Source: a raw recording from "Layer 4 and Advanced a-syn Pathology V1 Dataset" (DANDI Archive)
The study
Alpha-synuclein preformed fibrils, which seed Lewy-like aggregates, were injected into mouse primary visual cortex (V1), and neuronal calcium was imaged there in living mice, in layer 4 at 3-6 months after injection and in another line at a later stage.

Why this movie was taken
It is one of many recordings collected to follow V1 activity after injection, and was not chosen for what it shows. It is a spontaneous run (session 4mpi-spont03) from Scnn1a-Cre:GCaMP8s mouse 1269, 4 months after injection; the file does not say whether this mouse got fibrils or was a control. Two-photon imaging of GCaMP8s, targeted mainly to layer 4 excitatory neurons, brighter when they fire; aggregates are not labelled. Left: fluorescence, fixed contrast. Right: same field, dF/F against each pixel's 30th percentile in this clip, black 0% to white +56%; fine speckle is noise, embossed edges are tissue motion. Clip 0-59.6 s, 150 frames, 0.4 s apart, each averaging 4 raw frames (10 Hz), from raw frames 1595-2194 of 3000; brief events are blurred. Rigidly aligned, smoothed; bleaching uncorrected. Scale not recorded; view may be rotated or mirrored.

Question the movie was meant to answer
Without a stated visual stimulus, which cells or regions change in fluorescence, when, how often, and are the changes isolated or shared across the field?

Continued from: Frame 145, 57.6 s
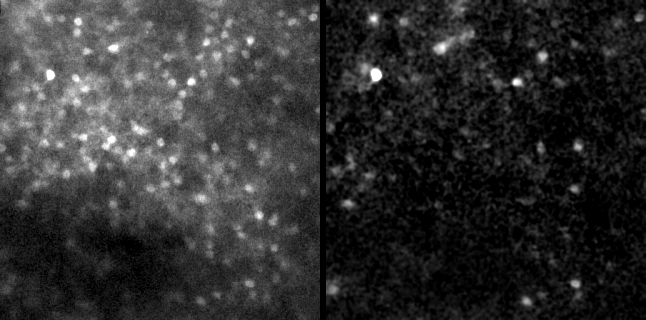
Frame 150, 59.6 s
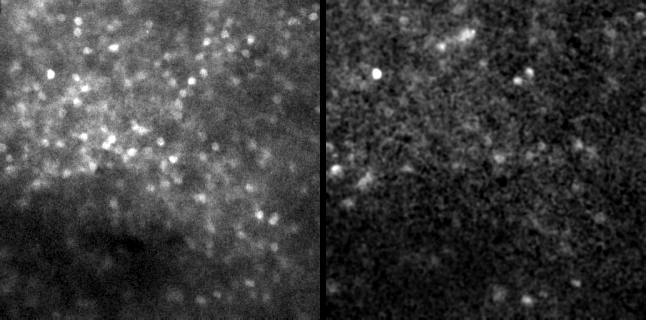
Layer 4 keeps a few neurons active through another field-wide dip, and the clip ends as the shared signal rebuilds. At 58.0 s the haze falls about 5% below baseline, shaded zone included, and recovers within 0.4 s, so brief a change that neuropil quieting and an overall brightness change cannot be separated. The climb to 59.6 s could be neuropil drive, though streaky texture at 59.2 s indicates some motion.

The dominant neuron above the cluster stays near the display maximum, now for almost 5 s, favouring repeated spiking. Its smaller saturated area suggests firing is slowing. On the upper sparser side, the active neuron holds as its neighbour turns on at 58.4 s and becomes the brighter of the two; their firing overlaps but is staggered. By 59.6 s a cell at the cluster's outer margin brightens, while one beyond the shaded zone stays raised.

The far end of the streak and the soma at its near end vary separately, with the far end now brighter, as separate cells or processes would.

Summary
Layer 4 excitatory neurons receive visual thalamic input, excite one another, and are restrained by inhibitory cells unlabelled here. Spiking admits calcium and brightens GCaMP8s. Over 59.6 s, firing was sparse and rotated among scattered neurons and small groups. A single cluster cell dominated at 0.0 s. Two touching neurons and a partner followed at 7.2 s, and the pair returned more weakly around 21 s. A sparser-side trio was strong at about 13.2-15.2 s, separated cells took over at 24.8-25.6 s, and a wider recruitment came at 34.0-34.8 s. One neuron between the cluster and the sparser side was strong at 16.8, 39.6-41.6 and 44.8-46.8 s. A neuron above the cluster fired at 36.4-39 s and again from 53.6 s to the end. A shared haze also rose and fell repeatedly, between about 15% below and 25% above baseline, with peaks near 7.2, 16.8, 25.2, 34.8, 51.2 and 56.8 s. The shaded zone followed it almost in proportion. It probably reflects neuropil calcium, with overall brightness changes possibly added. The pathology status is unknown, so none of this can be assigned to fibrils.

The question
The movie answers partly. Which cells change, and when, is fairly clear: individual somata light up throughout the field, usually for under a second to a few seconds, with some lasting longer or recurring. Isolated firing is best seen at 0.0, 25.6 and 45.6 s, where cells stand out against a dark field. Shared change is clear at 16.8 and 34.8 s, but its cause is not proven. It returned irregularly, often within several seconds, with abrupt drops at 18.0, 37.6, 43.6, 54.4 and 58.0 s. Across these drops resting somata stayed sharp and usually lost less contrast than the surrounding light, so a focus shift or a purely uniform dimming explains them poorly. Field-wide swings also occur in another spontaneous run of this mouse and in runs of two other mice, so they are not peculiar to this clip. Exact event rates and correlations need per-cell traces, and weak firing in the shaded zone is undersampled.

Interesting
1. The neuron above the cluster stayed lit for about 6 s at the end while neighbours came and went. It could reflect prolonged spiking, or slow calcium clearance in an unhealthy cell. In its earlier bout the signal fell by more than half within about a second, which favours prolonged spiking. I am confident of the duration, less so of the cause. Targeted electrophysiology, decay measurements across sessions and later aggregate staining would help.

2. The late haze was strongest above the cluster (56.4-56.8 s) and lingered there at 57.2 s, suggesting regional neuropil drive. In layer 2/3 of mouse V1, neuropil fluctuations are coherent over at least 200 micrometres (PMC5519560). Confidence is low, because focal tilt could mimic it. A calcium-independent marker, volumetric imaging, and pupil and running records could separate these.

3. Neighbours often overlapped without matching, including the upper sparser-side pair at 58.4-59.6 s, and the group above the cluster recurred with changing members. This could mean flexible ensembles sharing input. I am moderately sure of the staggering, but not that ensembles exceed chance. Neuropil-corrected full-rate traces from the whole run, tested against shuffled timing, would show whether pairs recur.

